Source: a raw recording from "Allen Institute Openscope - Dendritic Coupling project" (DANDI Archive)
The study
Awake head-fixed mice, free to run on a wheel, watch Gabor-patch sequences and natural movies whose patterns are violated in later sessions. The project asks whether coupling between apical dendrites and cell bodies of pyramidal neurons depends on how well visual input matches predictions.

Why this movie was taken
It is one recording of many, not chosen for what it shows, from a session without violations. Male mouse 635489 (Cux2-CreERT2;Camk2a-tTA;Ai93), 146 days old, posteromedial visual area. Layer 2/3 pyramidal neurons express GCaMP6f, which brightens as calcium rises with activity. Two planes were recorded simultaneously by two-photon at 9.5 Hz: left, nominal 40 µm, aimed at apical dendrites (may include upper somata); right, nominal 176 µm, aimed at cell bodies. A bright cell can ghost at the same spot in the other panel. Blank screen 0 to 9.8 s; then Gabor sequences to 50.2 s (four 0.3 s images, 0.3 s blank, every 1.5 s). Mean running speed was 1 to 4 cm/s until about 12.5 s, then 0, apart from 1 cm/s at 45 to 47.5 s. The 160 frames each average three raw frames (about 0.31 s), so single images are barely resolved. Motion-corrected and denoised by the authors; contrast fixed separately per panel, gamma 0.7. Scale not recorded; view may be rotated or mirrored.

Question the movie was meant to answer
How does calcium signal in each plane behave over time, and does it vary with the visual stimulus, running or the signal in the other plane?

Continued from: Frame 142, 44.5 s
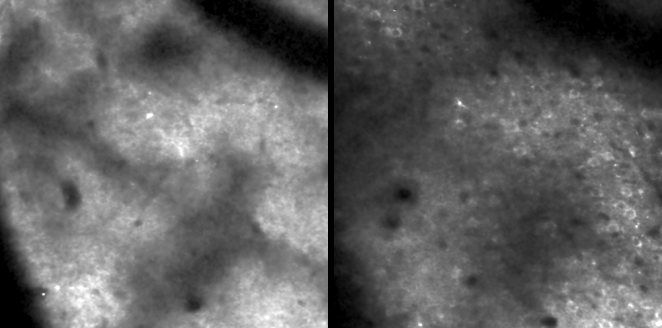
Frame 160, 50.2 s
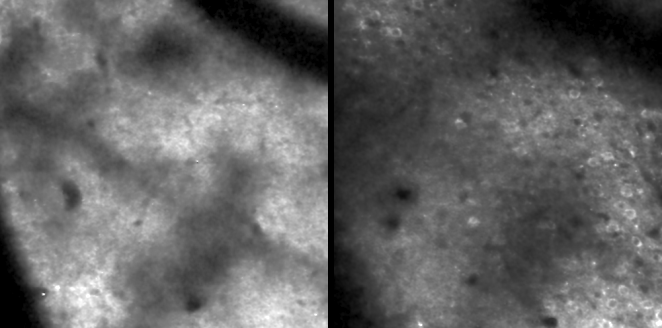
The branched tuft-plane event ends, and layer 2/3 returns to sparse, staggered firing. The compact shallow element and the deep source with the thin extension both peak at 44.8 s, are much dimmer at 45.4 s and are nearly gone by 46.4 s. Their similar timing fits a possible link, but calcium clearance alone would make unrelated events fade alike, and the shallow event does not recur.

During the slow run several deep cells brighten within about a second and a half. A source in the sparse lower left region, at or beside the soma that fired at 11.4 s, is bright at 45.4 to 45.7 s; a member of the touching pair and a small right-hand source rise at 45.7 s; and a soma near the right edge climbs to near saturation at 46.4 s and stays bright until 47.0 s, probably after several spikes. This is denser firing than usual, but one short run cannot show that running caused it. A small shallow spot matches the right-edge cell's position and time, so it is probably a ghost. The diffuse neuropil signal peaks in both planes at 45.4 and 47.0 s, with a dip between them, so no sustained running response is evident.

A soma in the upper left corner fires at 49.5 to 49.8 s, and at 50.2 s, during the final blank, a soma left of the dark central zone brightens. The latter was low near the equivalent point at 47.3 s, which argues against a reliable stimulus response.

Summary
Layer 2/3 pyramidal neurons fire when their summed inputs reach threshold; calcium entering with spikes brightens GCaMP6f, then is cleared. From other work, feedforward input arrives largely near the soma and feedback in the tuft, and dendritic spikes can link the two.

Here, a few somata fired bursts at staggered times while most stayed near baseline. This began on the blank screen while the mouse walked (0.6 to 7.9 s), and similar sparse firing appeared during Gabor sequences (11.4 s) and with the mouse still (13.3, 18.9, 26.8 and 34.4 s). Most events faded within about a second, and some cells burst repeatedly: the ring near the upper vessel at 3.2, 20.2, 26.8 and 34.4 s, and the upper cell at 0.6, 2.2, 5.0, 6.6 and 14.2 s. Quieter spells intervened, as at 33.1 and 37.2 s. The shallow plane showed few distinct events: a thin process at 2.5 s, a streak at 27.4 s and a branched element at 44.5 s, gone by 46.4 s. Its diffuse neuropil signal was not steady, but rose and fell over a range of about 4 per cent together with that of the deep plane. Another soma was brightening at 50.2 s.

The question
The movie answers partly. Deep signals are sparse, brief and cell-specific; shallow signals are mostly diffuse. No visible cell responds reliably to Gabor sequences: bursts precede them (3.2 s) and fail to repeat at equivalent points (23.8 versus 26.8 s; 41.0 versus 42.3 s), and neither burst onsets nor the diffuse signal follow the 1.5 s cycle. Weak or image-specific tuning remains untested. Running is not required (18.9 s) and does not by itself sustain firing (8.5 to 10.4 s); firing was denser during the slow run after 45 s, but too little running was sampled. The planes do covary: the diffuse signals correlate at about 0.9 even outside active cells, and somatic bursts tend to start when the shallow signal is high (11.4, 37.5 and 42.3 s; correlation about 0.45, more than with any time shift tried). A shared change in network activity could explain this, but brain movement could contribute; leakage alone looks too weak, because ghosts of single somata carry a much smaller share of the signal. Coupling within single neurons is unresolved. Matched shallow spots at 1.9, 3.2, 19.2, 30.6 and 46.4 s are probably ghosts; 44.5 s offers one displaced, possibly chance coincidence.

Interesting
1. Resting brightness predicts bursting poorly. Several ring-shaped somata stay bright and steady, whereas a soma almost invisible at 0.0 s is bright at 7.9 s and intense at 11.4 s. Expression and resting calcium may differ from activity. I am fairly sure of the contrast, less of its cause. Test: combine cell-attached recording with an activity-independent label to separate spikes from expression.

2. Bursts come in staggered groups separated by lulls (30.3 to 31.6 s, then 33.1 s; lull near 36.5 s, then firing by 37.5 s), somewhat more clustered than shuffled times, and the diffuse signal of both planes swings with them. Fluctuating arousal or shared recurrent input could cause this. Confidence is moderate for the link, low for the cause; another recording of this mouse, made while it stood still, shows a similar but weaker link. Test: add pupil, local field potential and a calcium-insensitive reference label, which would expose movement.

3. The branched shallow element and displaced deep source brighten together at 44.5 s and fade together, but the deep source fired at 42.6 s without a comparable shallow rise. They could belong to one neuron whose weaker bursts fail to invade the tuft, or be unrelated. Confidence is low, from one event. Test: trace the cell in a z-stack, then seek repeated coincidences after ghost correction.

